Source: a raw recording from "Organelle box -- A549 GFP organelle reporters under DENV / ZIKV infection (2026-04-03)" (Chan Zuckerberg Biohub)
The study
Live A549 human lung adenocarcinoma cells, each well carrying one GFP-tagged organelle marker, were imaged in 3D every 6 h on a spinning-disk confocal, in two uninfected wells, one dengue-virus well and one Zika-virus well. The collection allows organelle and cell appearance to be compared across conditions.

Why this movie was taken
It is one of 9 fields filmed with this marker in the Zika well (D2), not chosen for what it shows. Left panel: GFP-tagged NCLN, an endoplasmic reticulum marker, as a maximum projection that may not span the full cell depth. Right panel: label-free phase of the same field, one plane. Both are grey; 0.352 µm per pixel. There are 4 frames, at 0, 6, 12 and 18 h after the first; filming began a few hours after virus was added, exact delay and dose not given. GFP is shown with gamma 0.7 and fixed contrast, and the brightest parts can saturate. Nothing was corrected for bleaching, drift or focus. No channel reports which cells are infected, and cells can move, divide or detach unseen between frames.

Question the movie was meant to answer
In a well given Zika virus, do the ER marker's distribution and brightness, and the cells' shape and number, change over 18 h, or stay the same?

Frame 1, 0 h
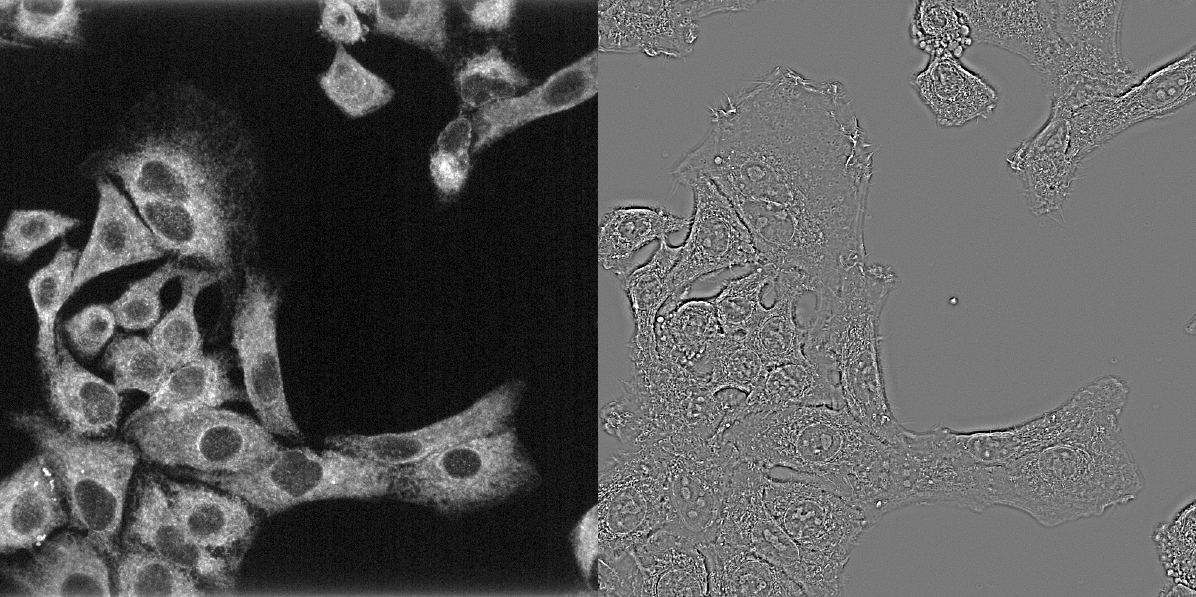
These A549 lung epithelial cells carry GFP on NCLN (nicalin), an ER membrane protein that, in other work, belongs to the BOS complex, which joins the translocon when multi-spanning membrane proteins are inserted (PMC9630114). The ER is continuous with the nuclear envelope and spreads outward along microtubules. Zika virus depends on this organelle: its polyprotein is threaded through the ER membrane, and its replication proteins bend that membrane into vesicle-filled compartments, typically near the nucleus. The experiment asks whether that takeover visibly redistributes the ER or costs cells their shape and attachment.

At this first time point, a few hours after virus addition, most cells keep an ordinary ER. NCLN fills the cytoplasm as a fine mesh, leaves the nuclei dark and outlines several with a nuclear-envelope rim. The ER thins toward cell edges: the very large spread cell, apparently with two nuclei, extends a broad lamella in phase that NCLN barely enters, probably because it is thin and ER-poor. Smaller, compact cells look brighter, partly because their ER is stacked deeper in projection. One small cell at the lower tip of the upper-right group is an exception: its ER is already heaped at one pole of the nucleus, over three times the typical ER signal, and its neighbour has a notched nucleus under an ER cap. Most cells are flat and attached in loose islands; one at the upper edge is rounded and covered in blebs, which could mean stress, rounding or early death. A few intense puncta in one cell could be aggregates or lysosomal marker. None of this identifies infected cells.

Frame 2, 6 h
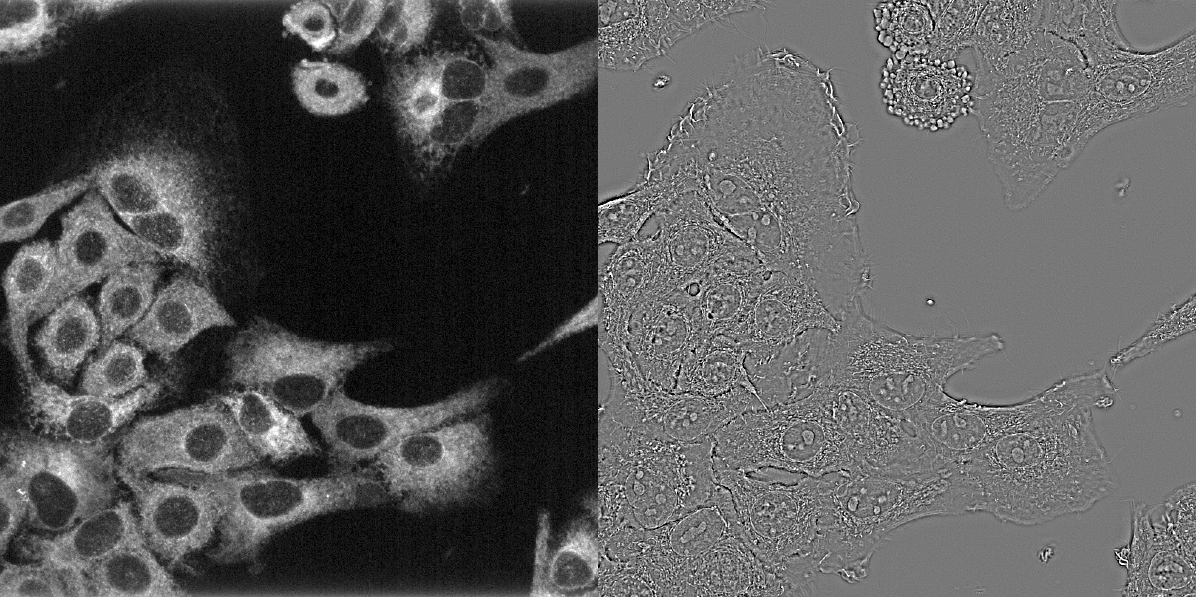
Dense ER beside the nucleus becomes more common over these 6 h, though most cells keep the even NCLN mesh. In the spread upper-right group, where one small cell already had a one-sided ER mass at 0 h, a bright mass now sits in a bay beside two nuclei. It is a ring, with a dim core a few micrometres wide and coarser, lacy ER around it. One island cell has a dense ER mass against its nucleus, and a lower-left cell has a milder one. In a Zika-infected astrocytoma line, the ER gathers into just such a juxtanuclear compartment, usually toroidal around the centrosome, present in 23% of infected cells at 12 h and 79% at 24 h (PMC8699624). These cells are therefore candidates. Local cell thickness or overlap could also brighten a projection, and infection is unmarked here.

The angular cell beneath the knobbly one has probably rounded up: a cell there now wears a ring of blebs, its ER drawn into a collar around the nucleus, and its neighbour still blebs too. Cortical contraction, stress or early death could all look like this. Elsewhere cells remain attached and motile. The compact island cells have spread into their gaps, and the giant cell keeps its ruffled lamella, so the island shows no general loss of adhesion.

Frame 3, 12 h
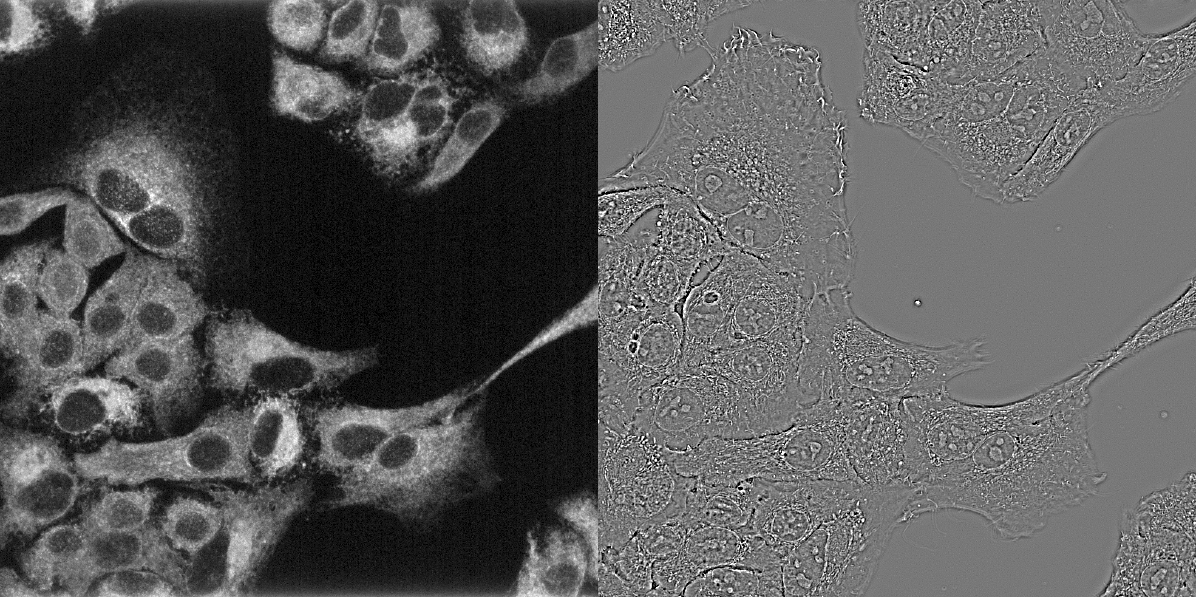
The ER masses beside nuclei persist and change shape, and at least one more cell has gained a strong one. The island cell flagged at 6 h now holds its NCLN as a crescent along a narrowed nucleus, but the dense area (about 155 square micrometres) and brightness have not risen, so existing ER was rearranged. Its neighbour to the left, which had a fairly even, lacy ER, now carries a similar mass with only sparse strands at its edge; its peak has gone from about 2.5 to 3.4 times the typical ER signal. The lower-left cell's patch lies against an indented nucleus without having grown. The upper group's ring has filled in to a patch beneath paired nuclei. Persistence over 6 h makes chance overlap less likely. In other work, Zika's juxtanuclear compartment bends the nucleus into a bean shape (PMC8699624), so infection is plausible but unproven; uninfected A549 cells can also have notched nuclei, and many neighbours here keep an even mesh.

Cell loss is not apparent. Flat, attached cells occupy the sites of both blebbing cells, within about 6 µm once stage drift is allowed for, so those cells most likely survived and respread; unseen replacement remains possible. My early-death reading is weakened accordingly. Two small cells in the compact island could be recent daughters. The spindle-shaped cell at the right, whose tip was almost at the island at 6 h, now overlaps it with a long process.

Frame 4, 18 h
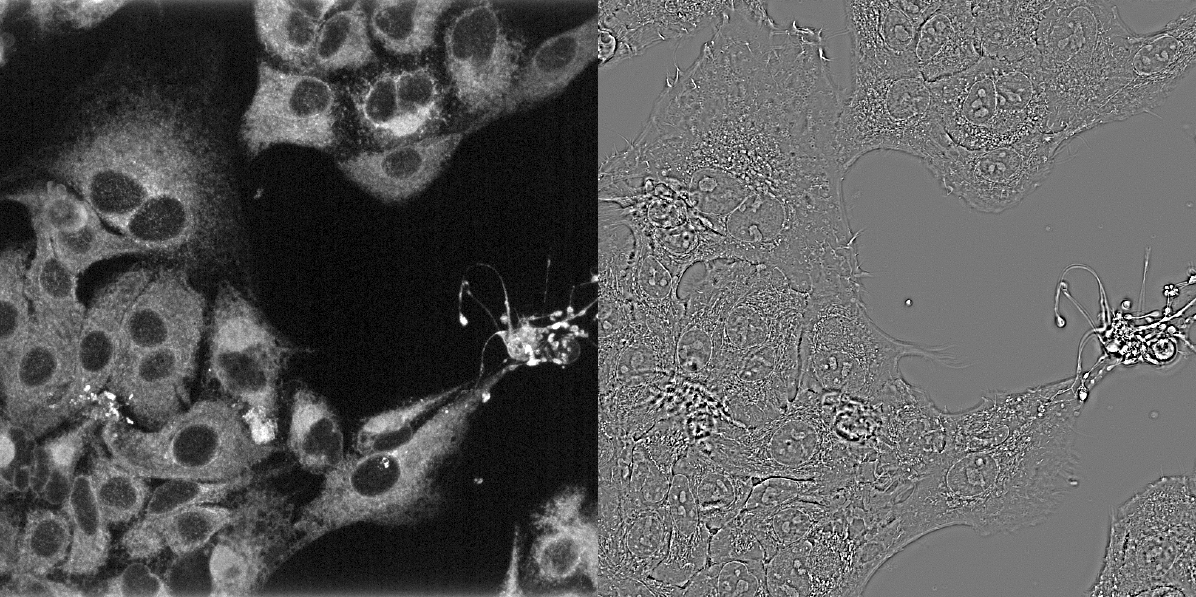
The spindle cell has probably collapsed where its process met the island, the first clear cell damage in this field: a shrunken, blebbed body remains, tethered by thin, beaded strands. NCLN fills both body and strands brightly, so ER was probably compressed and drawn into them as the cell retracted, though part of the brightness is sheer compaction. In phase, three granular, bubbly clusters have appeared in the island. One is a rounded, blebbing cell body with modest NCLN, lying against a small cell beside the giant cell. The other two coincide with intense NCLN clumps near where the cells with dense ER crescents lay at 12 h. They are probably ER-containing debris, but whose is unknown. The right-hand crescent cell probably survived: next to its clump lies an intact cell with dense ER against a scalloped nucleus, and the cells there have as many nuclei as before. The left-hand one is no longer recognisable at its place; it may have died or moved.

ER concentration therefore does not mean immediate death. The upper group's patch persists at about the same area, now a dense crescent under paired nuclei, with sparse ER around it. At the lower left, a dense ER patch adjoins several dark lobes outlined by NCLN, perhaps a lobulated nucleus; milder lobing occurs in uninfected A549 cells too. Most neighbours stay attached with an even mesh, and one elongated upper cell has spread. Infected A549 cultures in other work begin to round at about 24 h (PMC9431523), so virus-induced death is plausible; ordinary culture death or light stress could contribute.

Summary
NCLN helps insert multi-spanning proteins into the ER membrane, so its GFP signal follows the organelle that Zika uses, in other work, for polyprotein processing and genome replication. At 0 h most A549 cells had an even ER mesh, sparse in thin lamellae, but one cell of the upper group already had a one-sided ER mass. By 6 h more cells had dense ER beside the nucleus, including a ring with a dim core in the upper group, and two neighbouring cells were blebbing. At 12 h crescents lay against narrowed or indented nuclei, mostly by rearrangement of ER already gathered, and flat cells occupied the blebbing cells' sites. At 18 h the spindle cell had probably collapsed into a blebbed body with beaded strands, one small cell body had rounded and blebbed, and two granular clusters held intense NCLN clumps of unknown origin. At least one crescent-bearing cell probably survived beside such a clump, and the upper group's crescent persisted, so crescents and death are not linked here. Many neighbours kept an even ER and stayed attached, so whatever acted here acted unevenly among cells.

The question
Partly. ER distribution changes in a minority of cells: dense juxtanuclear ER is present in one at 0 h, in several by 6 to 12 h, and persists to 18 h. Rings, crescents and bent nuclei match the Zika compartment described in an astrocytoma line, seen in 23% of infected cells at 12 h and 79% at 24 h (PMC8699624). Brightness rises locally in these masses and in collapsed material, but thickness, compaction and saturation contribute. Typical ER signal falls by about 19% while ER-covered area grows from about 46 to 60% of the field. Three uninfected fields show similar spreading, with signal change from none to a 12% fall, so this part is largely explained by spreading, growth or bleaching. Most cells remain flat; strong shape damage is clearest at 18 h, after apparently reversible blebbing at 6 h. Attached cell number does not obviously fall; movement, division and field edges prevent a reliable count. The movie cannot attribute the ER masses or deaths to Zika, because infection is unmarked, and notched nuclei and some bright one-sided ER also occur in uninfected wells.

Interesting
1. The upper group's ER mass is a hollow ring at 6 h, then a filled patch cradled by paired nuclei to 18 h. It could be a viral replication compartment, which is often toroidal around the centrosome in other work (PMC8699624), or ER crowded around the centrosome of a binucleate cell. The persistence is fairly certain, the cause is not. Staining for double-stranded RNA or NS3, pericentrin and cell borders, in infected and uninfected wells, would separate these.

2. The two blebbing cells at 6 h kept visible nuclei, and flat cells lay within about 6 µm of their sites at 12 h, allowing for drift. Transient cortical contraction or respreading after division could explain this; replacement is possible but less likely. Confidence is moderate, and blebbed round cells also occur in an uninfected well. Imaging every few minutes with a caspase reporter and nuclear label would test it.

3. At 18 h, bright NCLN puncta overlie the nucleus of a cell touching the collapsed cell's strands. The cell may have engulfed ER-containing debris, or the puncta may be its own aggregates or debris lying above it. This is a low-confidence guess. Optical sections, a lysosome dye and mixed cells with differently tagged ER would distinguish them.

